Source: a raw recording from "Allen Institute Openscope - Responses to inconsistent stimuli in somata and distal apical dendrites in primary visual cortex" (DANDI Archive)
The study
The authors habituated head-fixed mice on a running disc to repeating, consistent visual stimuli, then introduced occasional inconsistent events over several imaging sessions. They imaged cell bodies or distal apical dendrites of layer 2/3 or layer 5 pyramidal neurons in primary visual cortex, to ask how each responds to pattern-violating stimuli and whether this changes with experience.

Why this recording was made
It is one of 50 sessions from 13 mice, not chosen for what it shows. The awake female (Cux2-CreERT2;Camk2a-tTA;Ai93, 93 days old) expresses GCaMP6f, which brightens when calcium rises with neuronal activity. One grey panel shows two-photon fluorescence from layer 2/3 cell bodies, 175 µm deep. Squares flow leftward (temporal to nasal) at 50 degrees/s throughout; from 12.8 to 16.9 s, 25% of them reverse direction. Recorded running velocity is 0 cm/s throughout; pupil diameter (2 s means) is 0.31 to 0.42 mm. The clip has 160 frames over 47.58 s, about 0.3 s apart, each averaging 9 raw frames, so faster changes are blurred. Pixels are 0.781 µm (field about 389 by 384 µm). The stack is motion-corrected, cropped and lightly smoothed, with fixed contrast and no bleaching correction; orientation may be rotated or mirrored.

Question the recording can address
Which cell bodies change in brightness, when, and is there any relation to the inconsistent flow?

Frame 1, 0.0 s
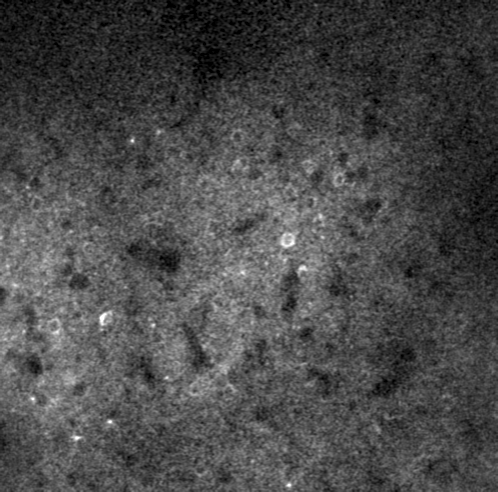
We are looking into layer 2/3 of primary visual cortex in an awake mouse that is sitting still, where excitatory pyramidal neurons carry GCaMP6f in their cytoplasm. When such a neuron spikes, voltage-gated channels admit calcium, the sensor binds it and the soma brightens, then fades over roughly a second or less as calcium is cleared. The indicator stays mostly out of the nucleus, so labelled somata appear as rings about 10 µm across. The diffuse haze between them is neuropil, the mesh of dendrites and axons, and the dark elongated gaps are probably blood vessels, which hold no sensor and shadow the tissue beneath.

These cells combine feedforward visual drive with local and top-down input. The experiment asks whether reversing a quarter of the squares, at 12.8 s, recruits cells that the steady flow does not.

For now the flow is consistent and the visible population looks mostly quiet. Most somata are faint rings barely above the neuropil. One ring near the centre and a lopsided, crescent-like soma to its lower left stand out, and small bright puncta may be processes cut in cross-section. One frame cannot separate current firing from high resting fluorescence or strong expression, so these two cells need following.

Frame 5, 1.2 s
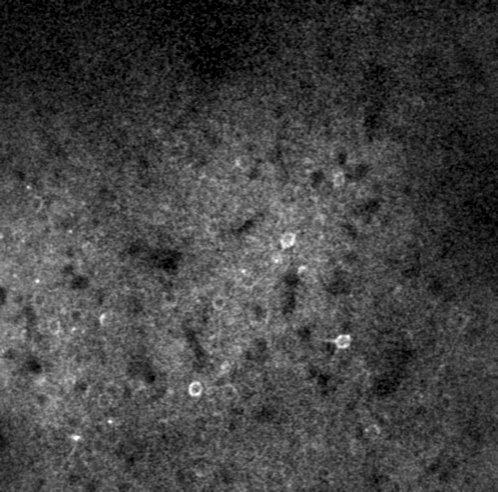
Different layer 2/3 neurons fire in brief, staggered bursts while the flow is still consistent, so the quiet first frame was only a moment between events. By 0.3 s a soma just below the crescent-like cell, one in the upper middle and one near the far right flare; the first and last fade sharply within a frame. Two cells about 45 µm apart follow at 0.6 s, when roughly a dozen somata and processes stand above baseline at once, and are dimmer at 0.9 s. At 1.2 s two more light up, one a barely visible ring before, the other with a short process. Such quick rises and losses probably reflect one or a few spikes each, driven by the squares or by ongoing cortical activity.

At 0.3 s a branching dendrite lights up around a lower-left punctum, which supports reading at least that punctum as a process; its soma is not identifiable, and backpropagating spikes are one explanation. The central ring stays bright throughout, favouring high resting fluorescence or sustained firing, whereas the crescent-like cell fluctuates and ends dimmer.

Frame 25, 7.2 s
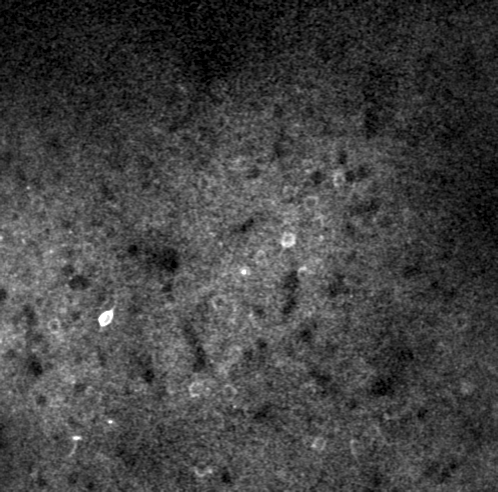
A few layer 2/3 neurons now fire repeatedly while the flow stays consistent. The crescent-like cell is the clearest: its soma is intensely bright at 2.1, 5.1 and 7.2 s and dim at 1.2, 3.3, 4.2 and 6.3 s, so calcium is loaded and cleared between separate bursts. Such large rises probably reflect several spikes each. As the second burst starts at 4.5 s, thin dendrites on both sides of the soma are briefly lit, probably by backpropagating spikes, and a short process is bright again at 7.2 s.

The upper-middle neuron that flared at 0.3 s fires again, more strongly, at 1.8–2.1 s. The lower cell that lit up at 1.2 s dims by 2.1 s and flares again at 6.3 s. Other neurons take a single turn here: a lower-middle soma at 3.6 s, one at the upper right that peaks at 4.5 s and fades gradually, and one near the bottom edge at 6.3 s. A punctum near the centre swells at 4.5 and 6.6 s.

The central ring barely changes, which increasingly favours high resting fluorescence, though steady firing remains possible. Because these bursts are staggered under constant flow, activity after 12.8 s must be judged against this spontaneous or flow-driven baseline.

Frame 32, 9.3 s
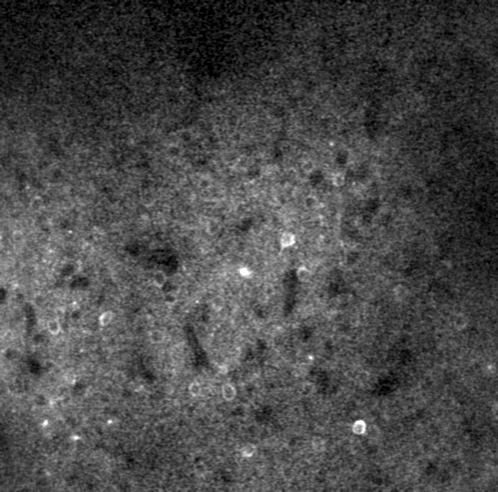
The crescent-like neuron finishes its third burst, similar in length to the two before it. Its soma stays intensely bright from 7.2 to 7.8 s, is much dimmer by 8.4 s and is only a faint ring by 9.3 s. The three bursts start about 2.5 s apart and each lasts a little over a second, so the cell is probably firing in repeated volleys rather than in single spikes. Renewed spiking probably kept calcium entry ahead of clearance until firing stopped, after which pumps and buffers brought calcium down. A saturated sensor could also prolong the plateau.

As it quiets, other layer 2/3 neurons take brief turns. The right-hand cell of a neighbouring pair in the lower middle flares at 9.0 s while its partner hardly changes, then fades by 9.3 s, when a faint ring toward the lower right becomes intensely bright. Neighbouring cells thus need not share activity.

The punctum near the centre also brightens and broadens at 9.3 s, as it did at 4.5 and 6.6 s. It may be a dendrite in cross-section filled by a backpropagating spike or local input, but its parent cell cannot be identified. All this precedes the inconsistent flow, so strong single-cell events alone cannot mark a violation response.

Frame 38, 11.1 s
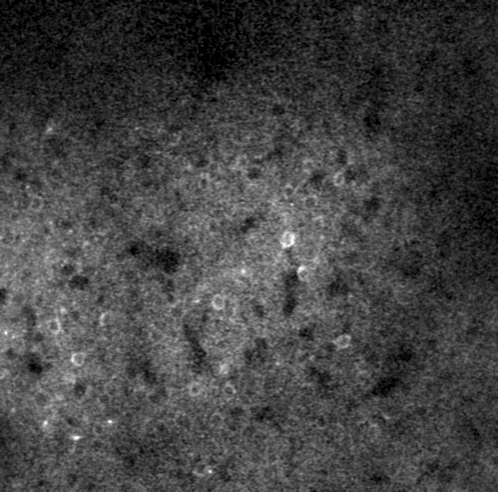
The strong single-cell events subside, and layer 2/3 returns to brief, weaker ones while the flow is still consistent. The lower-right neuron that was intensely bright at 9.3 s is much dimmer at 9.6 s and indistinct by 9.9 s, so its spiking had probably stopped and calcium was being cleared. It brightens again at 10.5 s, less strongly, and is faint at 10.8 s, perhaps after fewer spikes. The central punctum also shrinks back by 9.9 s, fitting a short calcium transient in a process.

The crescent-like neuron stays dim apart from a slight rise at 10.5 s, when a ring just beside it appears and then fades. At 11.1 s three separate somata stand out modestly: one below the crescent-like cell, one left of the vessel-like gap near the centre and one to the right. They may be firing weakly, but slight axial brain motion could also make faint rings come and go, as the lower-middle pair does around 10.2 s. No population-wide rise precedes the reversal.

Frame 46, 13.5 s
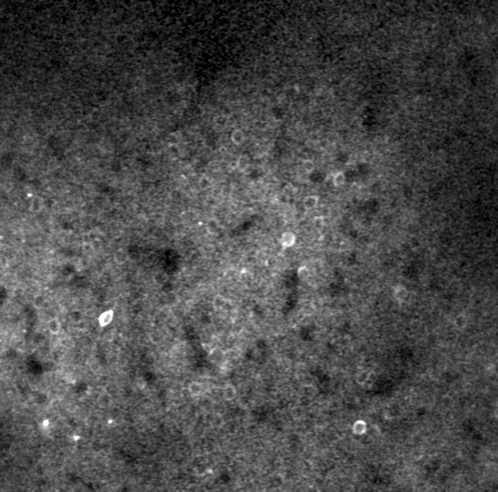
The crescent-like neuron starts a new burst within a few tenths of a second of the flow reversal at 12.8 s. Its soma is at its faintest through 12.6 s, already clearly brighter by 12.9 s, and climbs further at 13.2 and 13.5 s, when a short process probably also fills with calcium. That latency would fit a visually driven response. But this cell already fired such bursts every few seconds under consistent flow, so the timing could also be coincidence. A second neuron at the lower right becomes a bright ring at 13.5 s, having been indistinct at 13.2 s. A lower-left punctum, probably a process, also brightens from 13.2 s.

Before the reversal, the three modest somata of 11.1 s fade by 11.4 s, and another lower-right cell, about 20 µm from the later one, flares at 12.3 s and dims by 12.6 s. Most of the population stays near baseline, so there is no broad recruitment so far. The central ring's dark nucleus looks partly filled at 13.5 s, perhaps from a slight focus shift, so newly visible faint rings are weak evidence of firing.

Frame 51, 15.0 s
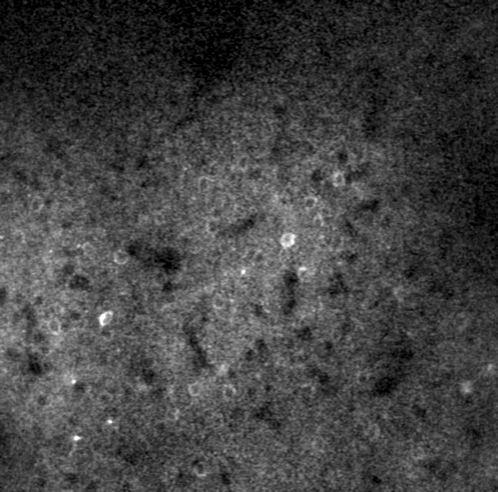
The crescent-like neuron is winding down a comparatively modest burst while the inconsistent flow continues. Its soma brightens through 14.1 s without staying solidly filled as it did in its earlier bursts, then dims stepwise and is still well above its faint pre-reversal state at 15.0 s. This fall is shallower than the one after its burst of 7.2–7.8 s, so a few further spikes are probably slowing it.

Around 13.8 s several neurons are active together: about ten somata and processes stand above baseline at once, the most since the first second. The soma beside the large vessel-like gap, above the crescent-like cell, appears then, peaks at 14.1 s and leaves a faint ring. The lower-right ring weakens at 13.8 s and is lost by 14.1 s, the lower-left punctum fades by 14.4 s, and two structures near the right edge brighten by 14.7 s, one of them a soma.

This moment comes about a second into the reversal, but the first second under consistent flow held as many active cells. The neuropil also looks brighter, yet the dim margins brighten with it, so an optical or focus change is a likely cause. Most cells remain near baseline, and these events do not establish a violation response.

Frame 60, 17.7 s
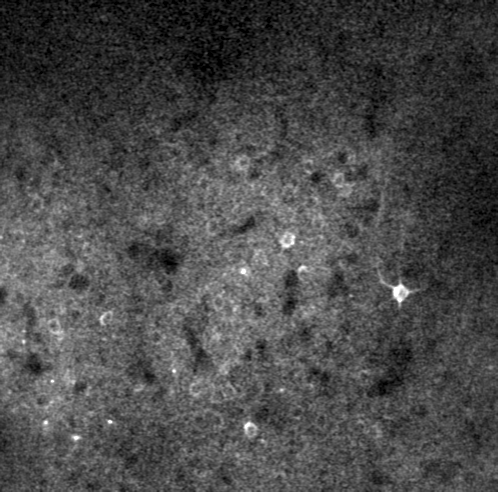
The crescent-like neuron fires twice during the inconsistent flow rather than continuously. Its calcium falls to a thin crescent at 15.3 s and starts to recover at 15.6 s, and its soma is bright again from 15.9 to 16.8 s. It dims from 17.1 s and is a faint crescent by 17.4 s, soon after the reversal ends at 16.9 s. This match is suggestive, but one trial of a cell that also burst under consistent flow cannot establish a response.

Other neurons fire briefly during the reversal: the soma beside the large vessel-like gap for a second time at 15.9–16.2 s and one near the left edge at 16.2 s, both quiet by 16.8 s.

Once the consistent flow returns, different cells take over. Two lower-middle somata flare at 17.4 s, about 0.5 s later, and are gone by 17.7 s. At 17.7 s a right-hand neuron indistinct at 17.4 s becomes intensely bright with several proximal dendrites, probably as a burst of spikes backpropagates, and another soma near the bottom flares too. The change of flow could have driven these, but 0.5–0.8 s is late for a direct visual onset response, so coincidence is plausible.

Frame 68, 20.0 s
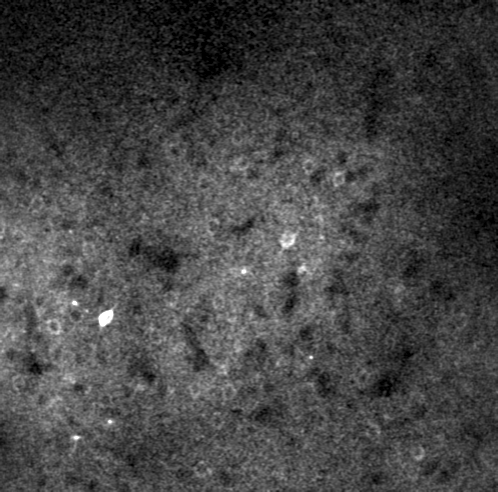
The crescent-like neuron bursts again under consistent flow, which weakens the link I drew between its firing and the reversal. Its soma is a faint crescent through 19.2 s, then intensely bright at 19.8 and 20.0 s with a short process lit, roughly 3 s after the reversal ended. Its own recurring burst pattern explains this as well as any delayed effect of the inconsistent flow.

Before that, several neurons are briefly active together. At 18.0 s the right-hand cell and lower-middle soma are still bright, two lower-right somata about 50 µm apart appear as rings, and the central punctum swells again. By 18.6 s most of this calcium has cleared, leaving the right-hand soma a dim disc. Shared input or network fluctuation could align these cells, but so could chance, and most of the population stays near baseline.

The lower of the two lower-right cells flares again at 19.8 s and is weaker by 20.0 s, when a punctum near the crescent-like neuron, probably a process, brightens.

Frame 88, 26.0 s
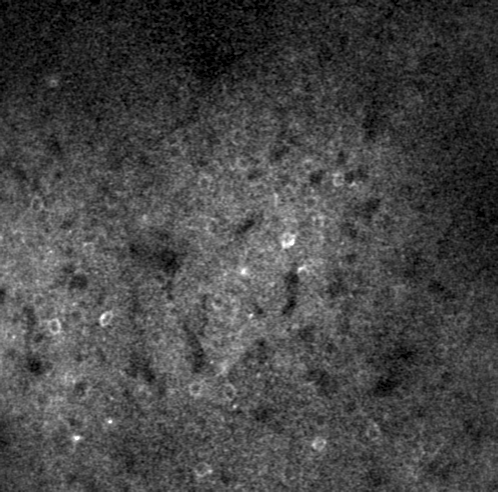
The central ring, steady until now, turns out to be a neuron that can fire a strong burst. It brightens sharply at 23.3 s, slackens at 23.6 s, then climbs to a solid, saturated soma with short processes lit at 24.2 s, and is back to its usual ring by about 26.0 s. Two volleys of spikes probably added calcium on top of a high baseline. Its constant brightness was therefore not a saturated sensor or a dead cell, and strong expression or high resting fluorescence remains the best reading.

The crescent-like neuron meanwhile ends its post-reversal burst. Its soma is still intensely bright at 20.9 s, much dimmer by 22.1 s and faint from 23.0 to 25.1 s, so spiking has probably stopped and calcium has been cleared; by 26.0 s it is a modest ring.

Other neurons join around the central burst. The lower soma active at 17.7–18.0 s flares at 23.9 s and is gone by 25.1 s, and a cell left of the crescent-like neuron flares at 24.2 and 24.8 s. A soma near the bottom is active in steps from 23.0 s and brightest at 25.7 s. A lower-left punctum, probably a process, peaks at 24.2 s. All of this happens under consistent flow, so the strongest event of this cell needs no violation.

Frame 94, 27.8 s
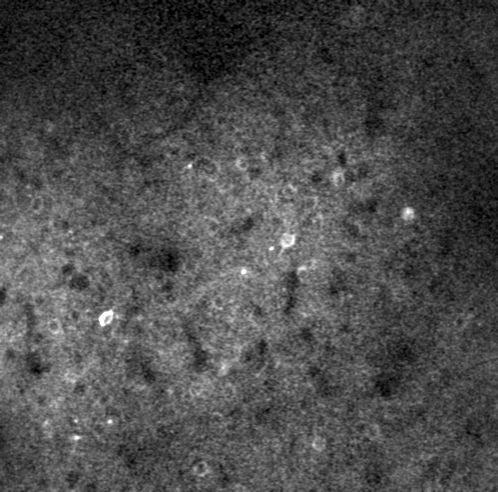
The crescent-like neuron starts a new burst about 11 s after the inconsistent flow ended, further evidence that it needs no violation to fire strongly. Its modest ring of 26.0 s fades until it is barely visible at 27.2–27.5 s, then the soma is intensely bright at 27.8 s. A rise this steep within one averaged frame probably reflects several closely spaced spikes.

Before that, a lower-middle soma flares at 27.2 s along with a process extending toward the left-hand cell of the neighbouring pair, whose ring also brightens. By 27.5 s the soma is much dimmer while part of the process stays bright, and by 27.8 s little remains. Spikes probably loaded its dendrite too; the joint brightening could be shared input or chance, and shows no connection. The soma near the bottom that has been active since 23.0 s flares again at 26.3 and 26.9 s, probably as separate brief spiking episodes. At 27.8 s a right-hand soma lights up as a filled disc, perhaps cut near its edge rather than through its nucleus.

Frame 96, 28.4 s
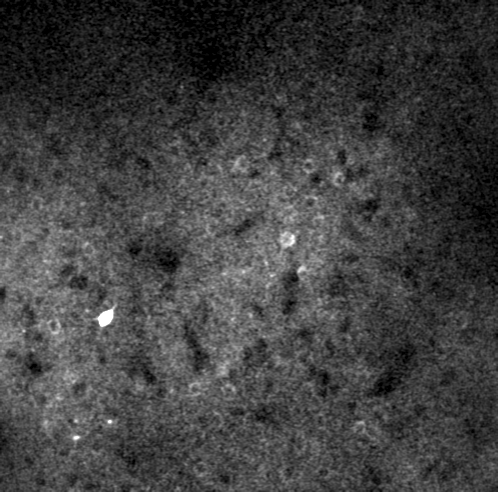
The crescent-like neuron is still building up its burst, with calcium entry outpacing clearance over at least 0.6 s. Its soma goes from a bright ring around a dark nucleus at 27.8 s to almost filled at 28.1 s and solid at 28.4 s, with a short process lit from 28.1 s. Continued spiking is the likely cause. The filled nucleus probably reflects intense cytoplasmic signal from above and below the plane at fixed contrast, rather than calcium sensor entering the nucleus.

Elsewhere activity is brief: the right-hand disc-like soma is nearly gone by 28.1 s, when a lower-left soma or process and a ring at the top edge flare; both are faint by 28.4 s. The long-visible central punctum also drops to almost nothing by 28.4 s, after one beside the central ring. Because the vessel-like shadows change shape too, a small axial shift probably moved these thin processes out of focus, so their loss is poor evidence of calcium clearance.

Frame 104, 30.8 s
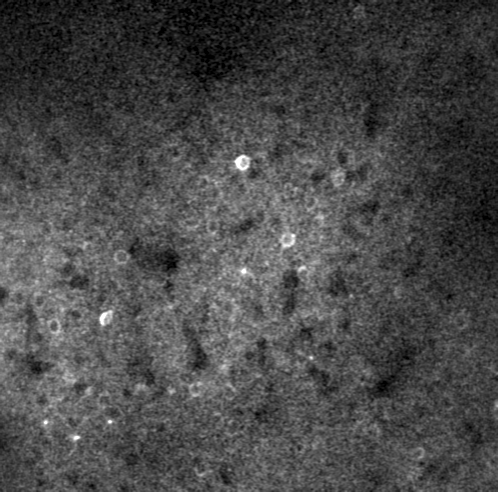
The upper-middle neuron becomes the strongest new source of activity, while the crescent-like neuron's calcium falls in an uneven way. The crescent-like soma is solid through 28.7 s, shows its dark nucleus again by 29.3 s, refills at 29.9 s and is a much weaker crescent at 30.5–30.8 s. More spikes probably interrupted calcium clearance.

The upper-middle soma goes from a faint ring at 29.3 s to a bright one at 29.6 s, with a thin process lit. It dims at 29.9 s, then climbs to its brightest at 30.8 s, suggesting at least two spiking episodes. Three nearby cells flare only briefly, one at 28.7 s and two at 29.3 s.

A modest ring appears beside the large vessel-like gap at 30.5 s, probably the cell active during the reversal, so it too may fire without a violation. The central punctum returns, supporting a focus shift at 28.4 s, though its later brightening could be calcium.

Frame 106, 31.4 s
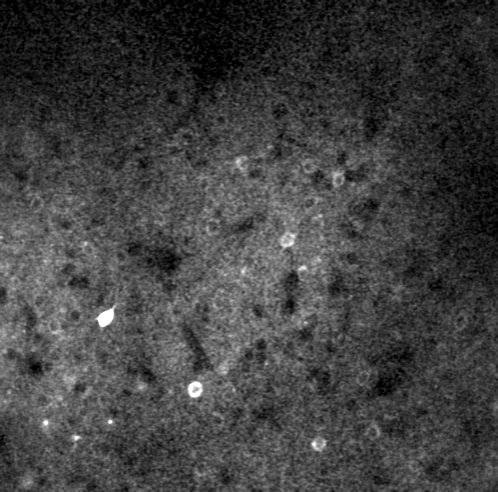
The crescent-like neuron reloads abruptly, and calcium now rises farther into its dendrites than in any earlier burst. At 31.1 s its weak crescent of 30.8 s has become a solid, intensely bright soma with thin processes running roughly 30–40 µm in opposite directions, plus a short stub. Backpropagating spikes probably opened calcium channels along these dendrites. The same two dendrites were lit more faintly at 4.5 and 20.6 s; because the soma saturates each time, it cannot show whether this burst is the strongest. By 31.4 s the soma is still full but only short stubs remain: thin dendrites clear calcium faster because of their high surface-to-volume ratio, though the vessel-like shadows also change shape, so a focus shift may contribute.

It is not alone: about ten somata and processes stand above baseline at 31.1 s. The left-hand cell of the lower-middle pair climbs from a faint ring at 30.8 s to a very bright one at 31.4 s while its partner stays faint, again showing independent neighbours. A soma near the bottom lights up at 31.1 s and persists. The upper-middle neuron stays bright at 31.1 s, then drops sharply by 31.4 s, as if its spiking had stopped.

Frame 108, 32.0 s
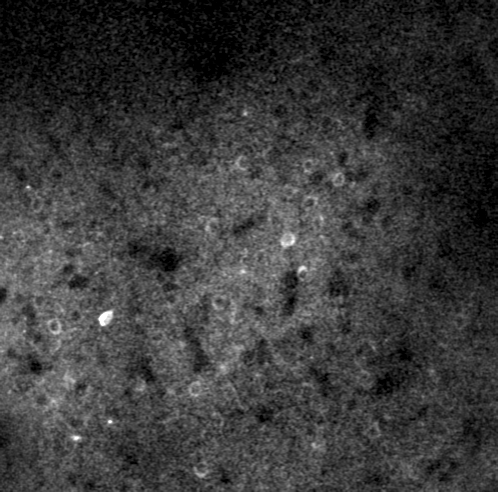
Calcium is being cleared from several layer 2/3 neurons at once, but at different rates, as expected if their spiking stopped at different times or left different calcium loads. The left-hand cell of the lower-middle pair collapses from a very bright ring at 31.4 s to a modest one at 31.7 s and a faint one at 32.0 s, so its firing was probably brief. The crescent-like soma stays solid through 31.7 s and only begins to dim at 32.0 s, its process stub retracting first. A large load, late spikes or sensor saturation could explain this lag. The soma near the bottom holds through 31.7 s, then is nearly lost. The whole field, dim margins included, is also about 5% darker at 32.0 s, so a focus or optical change exaggerates these falls slightly.

A ring left of the crescent-like cell and one at the bottom edge become clearer, but a slight focus shift could explain both.

The bright arc just below the central ring, beside a vessel-like gap, now opens into a soma-sized ring, so it is probably the edge of a cell and not a process.

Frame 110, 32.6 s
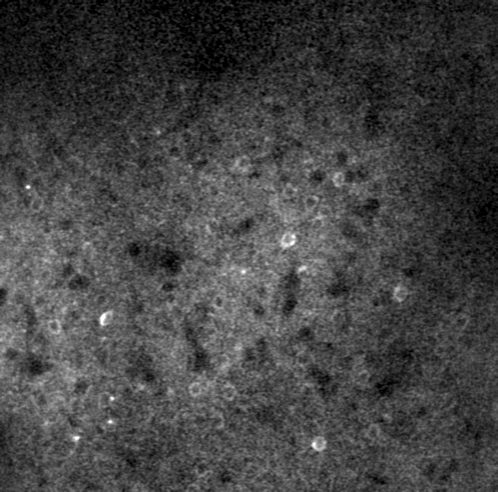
The crescent-like neuron is now clearing the calcium from its strong burst. Its soma falls stepwise from solid at 32.0 s to a bright crescent around a reappearing dark nucleus at 32.6 s. With no visible rebound, its spiking has probably slowed or stopped, and the previously lit processes remain dim.

As it quiets, two other layer 2/3 somata turn on within one frame: one near the bottom, perhaps the cell active at 31.1–31.7 s, becomes a bright ring at 32.6 s after being indistinct at 32.3 s, and a right-hand one appears more weakly. The right-hand cell of the lower-middle pair shows a faint ring from 32.3 s, though this is too weak to call firing.

The ring below the central cell shrinks through an arc to a punctum, supporting the cell-edge reading and indicating a slight focus shift. That shift could also explain the puncta brightening at the left, so only the larger somatic changes are good evidence of activity.

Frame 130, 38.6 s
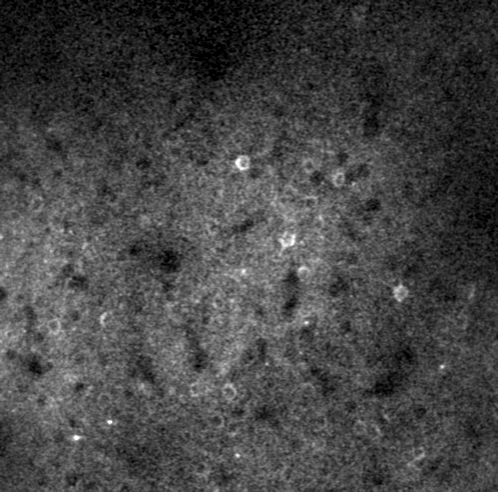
The crescent-like neuron finally pauses, its spiking probably at rest. Its soma dims further by 33.5 s and stays a faint arc in every frame from about 34.1 s to 38.6 s, the longest silence it has shown.

Other neurons go on taking short, staggered turns. The soma near the bottom and the weak right-hand one are lost by 33.5 s, when the central punctum swells into an intense spot, small again by 34.7 s. Nearby cells and vessel-like shadows change little, favouring a calcium transient over a focus shift, perhaps in a thick dendrite. The disc-like right-hand soma of 27.8 s lights up intensely again at 35.0 s and has faded by 35.6 s, a soma at the upper right flares at 36.2 s, and the upper-middle neuron and a cell near the left side flare at 37.1 s.

From 38.0 s the right-hand neuron that fired with dendrites at 17.7 s brightens again, peaking at 38.3 s with short processes, when a lower-right cell flares too; the upper-middle neuron follows at 38.6 s, having been indistinct at 37.7 s. Their near-coincidence may be shared input or chance, and again needs no inconsistent flow.

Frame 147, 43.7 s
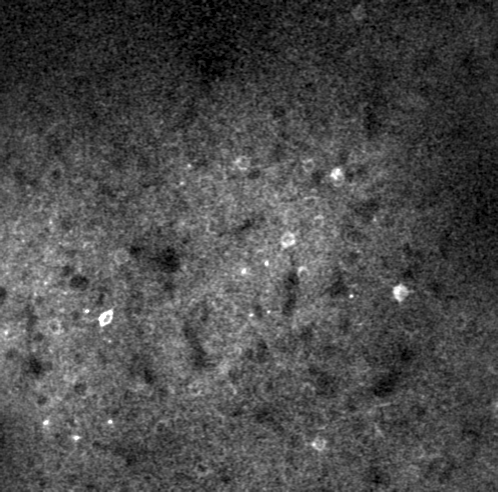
Several layer 2/3 neurons become active in quick succession just before 43.7 s. The right-hand neuron leads: it is intensely bright with branching dendrites by 43.1 s, probably as spikes backpropagate, and is already declining at 43.7 s. The soma beside the large vessel-like gap, active during the reversal, is a bright ring at 43.4 s under consistent flow. At 43.7 s the crescent-like neuron ends about 10 s of silence as an intensely bright ring with pointed process stubs, almost 27 s after the reversal ended, while an upper-right ring and a soma near the bottom brighten too. Shared input or a network fluctuation could recruit these cells in turn, and so could chance. Several new puncta may be active processes or a slight focus shift.

Earlier activity was brief. The upper-middle neuron stays bright to 39.2 s, fades by 39.5 s and flares once more at 40.7 s. At 40.4 s a soma beside the central ring and the right-hand cell of the lower-middle pair flare, then nearly vanish by 41.3 s. At 42.8 s a dendrite-like process about 50 µm long lights up without an identifiable soma, perhaps from backpropagating spikes or local input. Consistent flow alone accompanies all this.

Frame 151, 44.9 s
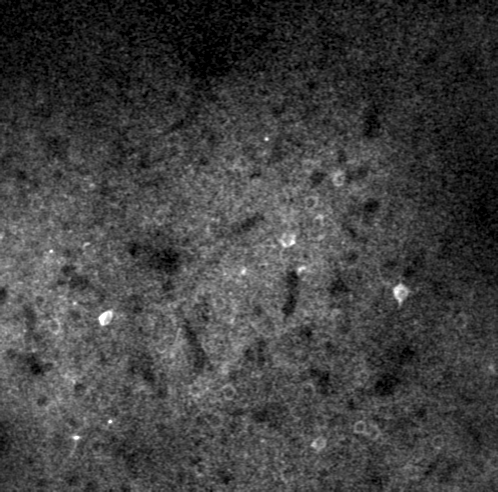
The joint activity of 43.7 s breaks up quickly, so these layer 2/3 neurons shared a moment of firing but not a common time course. The upper-right soma falls to a modest ring by 44.0 s, and the soma near the bottom is almost lost, as expected after brief spiking. The crescent-like neuron instead keeps loading calcium: its ring fills by 44.0 s and is solid with tapered process stubs at 44.3 s, then softens slightly by 44.9 s, so its spiking probably outlasted theirs.

The right-hand soma dims through 44.0 s, is barely visible at 44.3 s and is bright again with a short process from 44.6 s, while the bottom soma recovers more slowly. Renewed spiking is likely, although the central punctum also dips at 44.3 s and vessel-like shadows change, so a focus shift may exaggerate the gap. It could also explain the loss of the new puncta and the two faint adjacent rings at the lower right.

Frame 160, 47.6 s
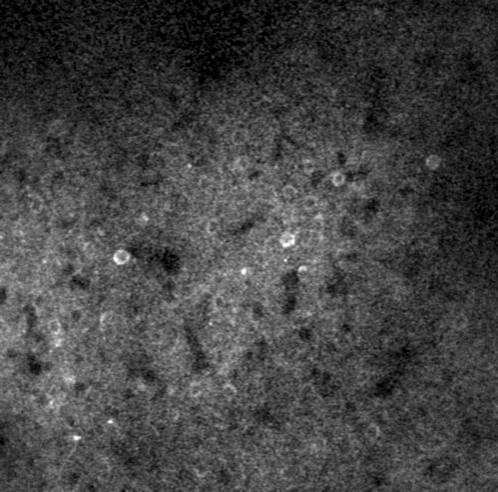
The crescent-like neuron refires once more before going quiet. Its soma drops to a crescent at 45.5 s, reloads to a bright ring at 45.8 s and a solid body at 46.1 s, then fades to a faint arc by 47.6 s, so spiking has probably stopped and calcium has been cleared.

Others overlap only partly. The upper-middle neuron flares at 45.8 s and weakens by 46.1 s, when the right-hand cell of the lower-middle pair lights up briefly. The central punctum swells almost to soma size at 45.8–46.1 s, so it could be a cell's edge as well as a thick dendrite. The right-hand soma is lost by 46.7 s.

The soma beside the large vessel-like gap, probably the cell active during the reversal, becomes a faint ring at 47.3 s and a bright one at 47.6 s. Its firing therefore does not require inconsistent flow. Sparse, staggered activity persists throughout, and this single reversal reveals no clear violation-specific recruitment.

